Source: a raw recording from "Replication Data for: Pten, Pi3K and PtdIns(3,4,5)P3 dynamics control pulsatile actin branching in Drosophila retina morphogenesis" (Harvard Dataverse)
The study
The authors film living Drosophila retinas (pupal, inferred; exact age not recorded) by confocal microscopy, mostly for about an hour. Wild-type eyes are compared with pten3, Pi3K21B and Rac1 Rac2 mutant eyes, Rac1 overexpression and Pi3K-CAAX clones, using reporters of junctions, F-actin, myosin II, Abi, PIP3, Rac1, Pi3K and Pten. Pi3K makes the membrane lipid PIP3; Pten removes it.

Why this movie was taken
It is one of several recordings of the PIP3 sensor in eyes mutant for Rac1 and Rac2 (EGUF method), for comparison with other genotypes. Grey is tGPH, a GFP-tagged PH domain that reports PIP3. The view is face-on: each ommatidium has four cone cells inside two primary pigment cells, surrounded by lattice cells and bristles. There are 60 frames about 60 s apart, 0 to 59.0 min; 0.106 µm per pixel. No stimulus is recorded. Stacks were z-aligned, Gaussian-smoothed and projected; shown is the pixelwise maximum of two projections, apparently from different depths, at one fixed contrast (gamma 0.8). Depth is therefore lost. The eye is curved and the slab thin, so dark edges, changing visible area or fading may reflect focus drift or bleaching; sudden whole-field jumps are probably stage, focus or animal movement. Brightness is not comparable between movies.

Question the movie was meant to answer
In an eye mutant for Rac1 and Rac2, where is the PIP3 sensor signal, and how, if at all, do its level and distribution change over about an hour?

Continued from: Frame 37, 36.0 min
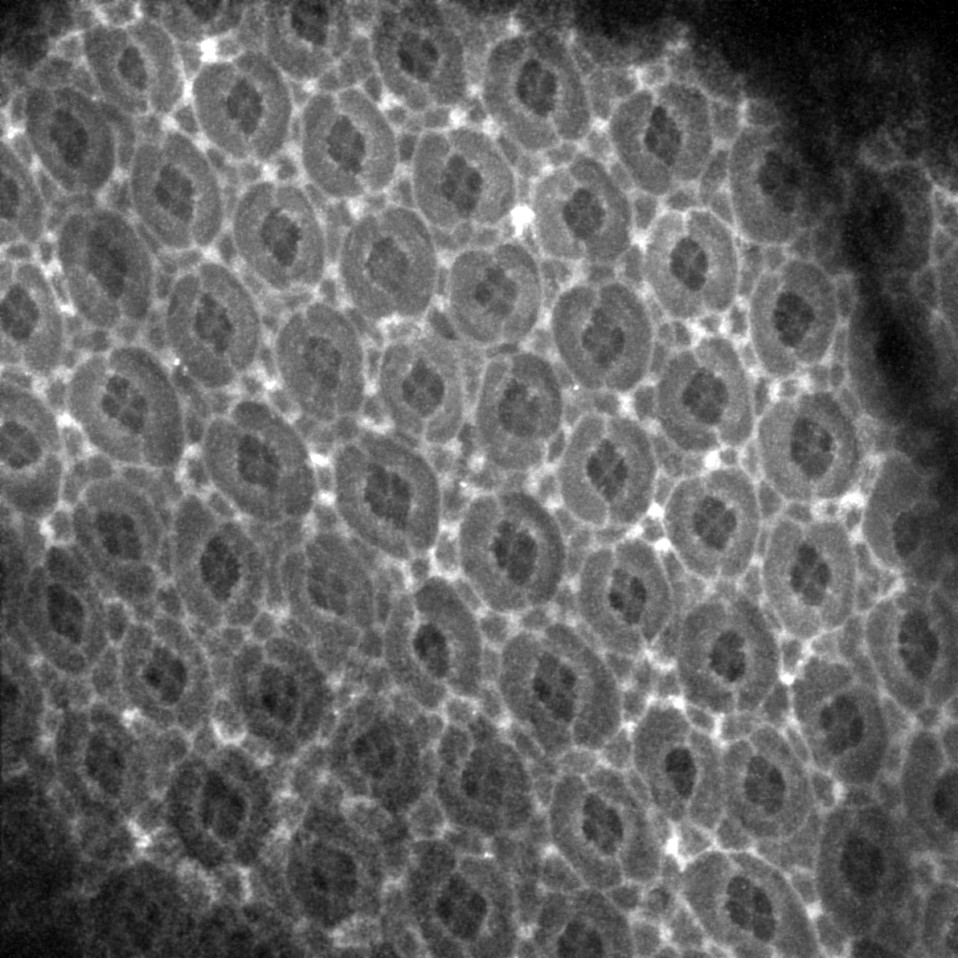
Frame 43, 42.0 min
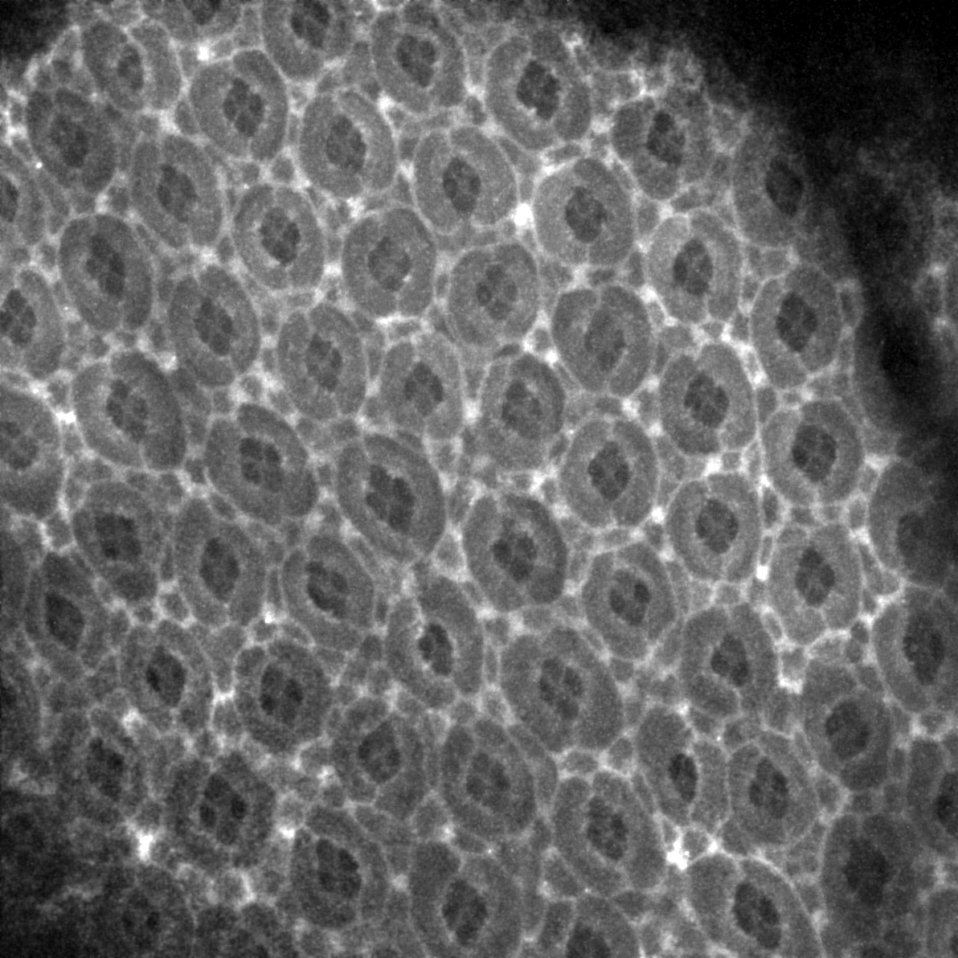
Without Rac1 and Rac2, lattice cells still produce PIP3 episodes lasting only minutes, and the cells beside them again stay open. Around a small cell between two central-lower ommatidia, tGPH strengthens at 37 to 38 min, then fades by 40 to 41 min, and the cell remains an open triangle at 42 min. As at the lower-middle junction, signal loss is not followed promptly by narrowing. The junction on the right that had strengthened by 36 min similarly frames a small open cell by 38 to 40 min before dimming.

The intense upper-left site holds until 39 min, then fades, while a lattice junction left of centre peaks around 40 to 41 min. The lower-left crescent is largely gone by 39 min, and a contact one cell-length away brightens by 41 min. Local Pi3K and Pten balance probably still drives this exchange, although nearby lower-left ommatidia are also becoming clearer as focus changes. The upper-middle patch persists, close to its previous size.

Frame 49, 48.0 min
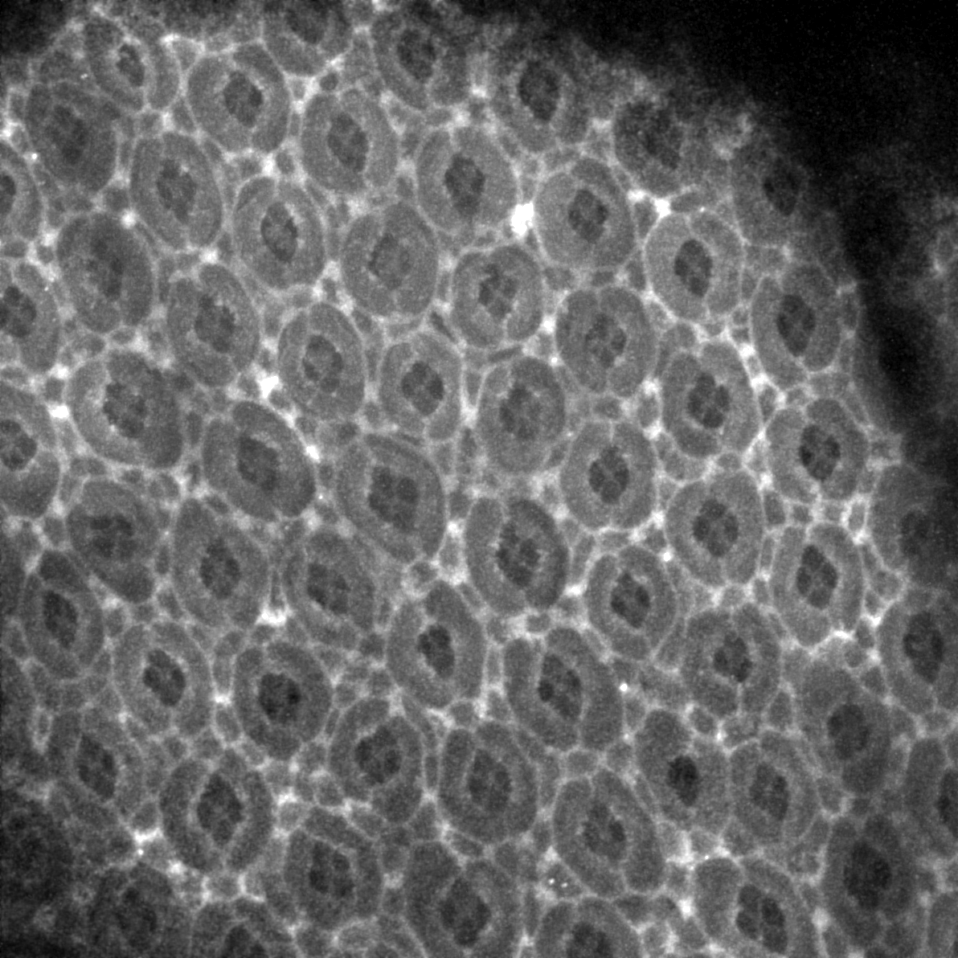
Lattice cells lacking Rac1 and Rac2 are still starting and ending PIP3 episodes independently, and the sites differ widely in lifetime. An intense cluster of lattice contacts low in the right half stays rich in tGPH through 47 min, then loses most of its signal by 48 min, though cell outlines around it blur then too. Left of centre, a junction between ommatidia that had dimmed at 43 to 45 min becomes strong again at about 47 min and holds, while another beside an upper-right ommatidium is also clearly stronger by 48 min. In the lower left, one contact keeps its signal and broadens along the base of a narrow lattice cell, whereas a patch two ommatidia lower shrinks after 44 min. A nearby small junction peaks only briefly, around 45 to 46 min.

Local changes in Pi3K and Pten activity probably still explain this mixture, though lower-left ommatidia become clearer as focus changes, so depth could contribute there. Along the upper-right edge whole ommatidia fade together, more consistent with the curved eye leaving the slab than with PIP3 loss. The upper-middle patch stays large and bright. Primary pigment and cone cells show no comparable local enrichment.

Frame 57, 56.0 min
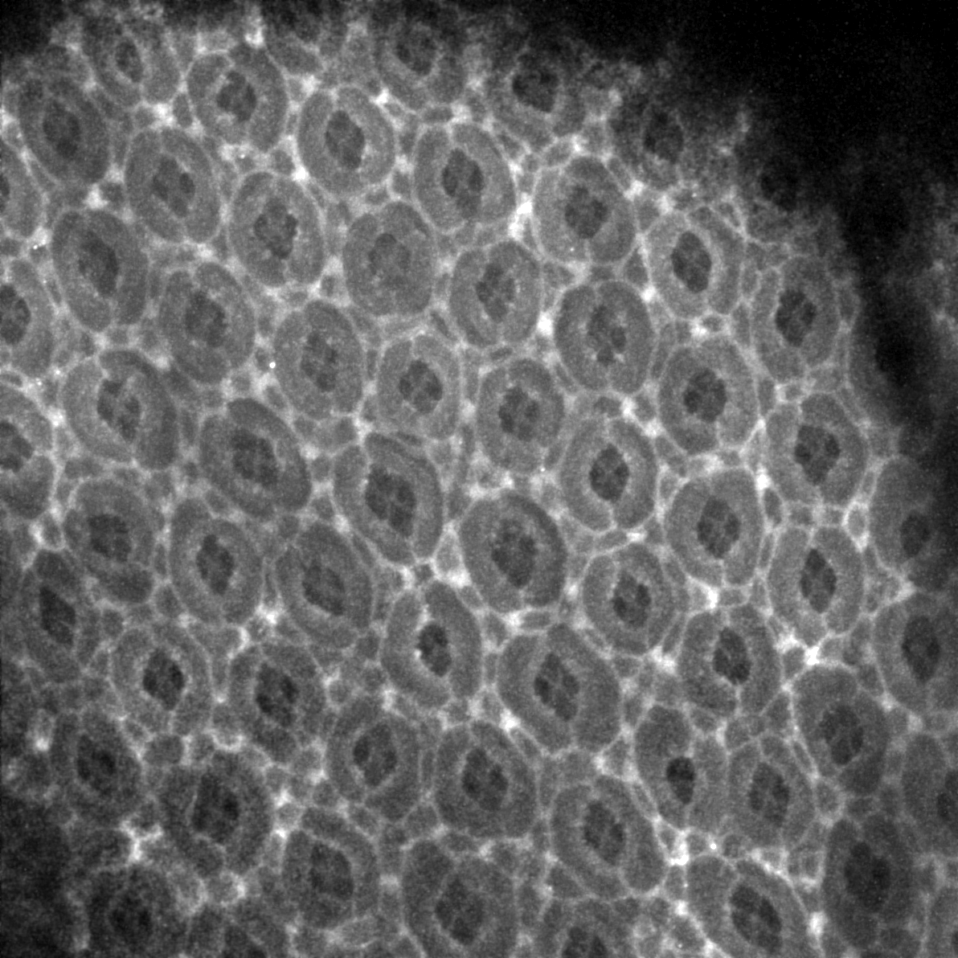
Lattice cells without Rac1 and Rac2 still switch PIP3 sites on while others end, with no sign of the activity running down near the end of the hour. Left of centre, the strong junction noted at 48 min holds its tGPH through about 52 min, then loses it, leaving little enrichment by 56 min. Another patch lower on that side fades earlier, from about 49 to 51 min. In the lower right, by contrast, a junction among several small lattice cells gains signal from 52 min and peaks around 55 min, and two junctions nearer the centre become strong by 55 to 56 min.

The upper-middle patch shrinks and dims after 51 min, so even this long-lived site varies, probably through lipid turnover or membrane rearrangement. Simultaneous gains argue against bleaching alone and again favour local Pi3K and Pten balance, though overlapping membranes could contribute. The darker lower-left edge more likely reflects depth. Primary pigment and cone cells stay mostly diffuse.

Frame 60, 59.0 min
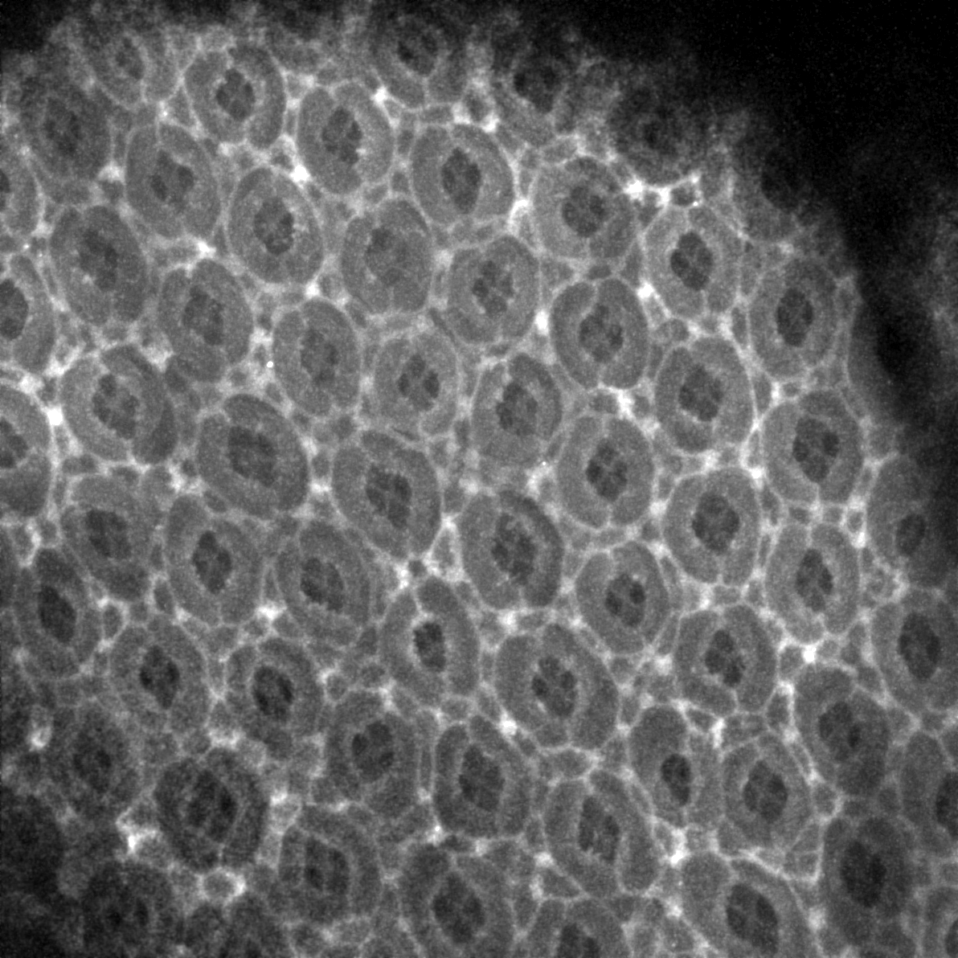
Lattice cells lacking Rac1 and Rac2 are still redistributing PIP3 in the last minutes. Near the centre, a small lattice cell between ommatidia looks filled with tGPH at 56 to 57 min. By 58 to 59 min it is an open triangle, with signal concentrated along its borders and at one corner. Its apical surface probably expanded, drawing apart membranes that had been crowded together, although a change of depth could also reveal the interior. The lower-right junction that peaked around 55 min shrinks, while contacts beside an upper-right ommatidium become intense by 59 min. That last gain lies near the slab edge, so focus may contribute.

Over the hour, tGPH is highest at lattice contacts, where bright sites mostly come and go within minutes, out of step. Lattice signal stays about 1.5 to 1.6 times that of primary pigment cells, with at most a slight fall in the last ten minutes. Rac1 and Rac2 therefore appear dispensable for some local PIP3 accumulation and turnover, probably set by Pi3K and Pten. Whether these episodes are weaker or less regular than normal requires wild-type measurements.

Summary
In the fly eye, lattice cells remodel the contacts they share with each other and with primary pigment cells. In other work, Pi3K makes PIP3, which promotes branched actin partly through Rac, and Pten removes it. Here, without Rac1 and Rac2, tGPH still concentrates along lattice contacts and corners, while primary pigment cells stay mostly diffuse and cone cells darkest. Lattice sites brighten and fade over minutes, out of step. One right-hand contact is strong at 1–4 min, intense at 11–17 and 29–33 min, nearly gone by 36 min, and partly enriched again near 50 min. Another site, in the upper middle, is about twice as bright as its surroundings from the start, conspicuous from about 4 min and persistent until about 51 min. Cells beside two of these episodes stay open when the signal ends (27–31 and 40–42 min), so PIP3 loss is not followed by a clear change in cell shape there. New sites are still appearing at 55–59 min. Local Pi3K and Pten balance probably drives this, although membrane crowding could contribute. Ommatidial arrangement is largely maintained.

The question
The movie answers this partly. In this mutant eye, tGPH is most enriched at lattice borders and multicellular junctions (0 min). Its distribution changes continually: the right-hand contact is bright at 13 and 31 min but dim at 42 min, while the upper-middle site is intense at 13 and 31 min and weaker by 59 min. Similar numbers of sites gain and lose signal in most intervals. Lattice, primary pigment and cone cells all brighten by about a quarter over the first 13–15 min, while lattice signal stays about 1.5–1.6 times that of primary pigment cells all hour; the shared rise is therefore probably optical, and darkening toward the edges is more likely depth drift. In a rough comparison with the other recordings, lattice fluctuations here lose half their correlation in 2–3 min, much as in two wild-type eyes, where bright lattice contacts also come and go. Two other mutant recordings changed more slowly but drifted more, so no genotype difference can be claimed. Projection, saturation of the brightest sites and the lack of a membrane control leave absolute PIP3 levels uncertain.

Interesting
First, some sites recur. The right-hand contact is strong in at least three periods, and a junction left of centre dims at 43–45 min and returns at 47–52 min. The gaps are unequal, so this is recurrence and not evidence of a fixed rhythm. It could arise from other Rho-family GTPases or Pi3K–Pten feedback. Confidence is moderate for recurrence, low for cause. Autocorrelation of many contacts, normalised to a membrane marker, would test it.

Second, at the lower-middle junction a thin process about 1.5 µm long extends from the PIP3-rich patch at its peak (22–23 min) and then vanishes. PIP3 may still support small protrusions through actin regulators other than Rac1 and Rac2, though a membrane fold would look alike. Confidence is low; faster 3D imaging with actin and membrane markers would test it.

Third, small lattice cells cluster and ommatidia differ in size, and the upper-middle site holds its signal unusually long. Incomplete sorting or cell removal could explain the pattern, and a bristle group the long-lived site. Confidence is moderate for irregularity, low for cause; junction, bristle and death markers at known ages would help.

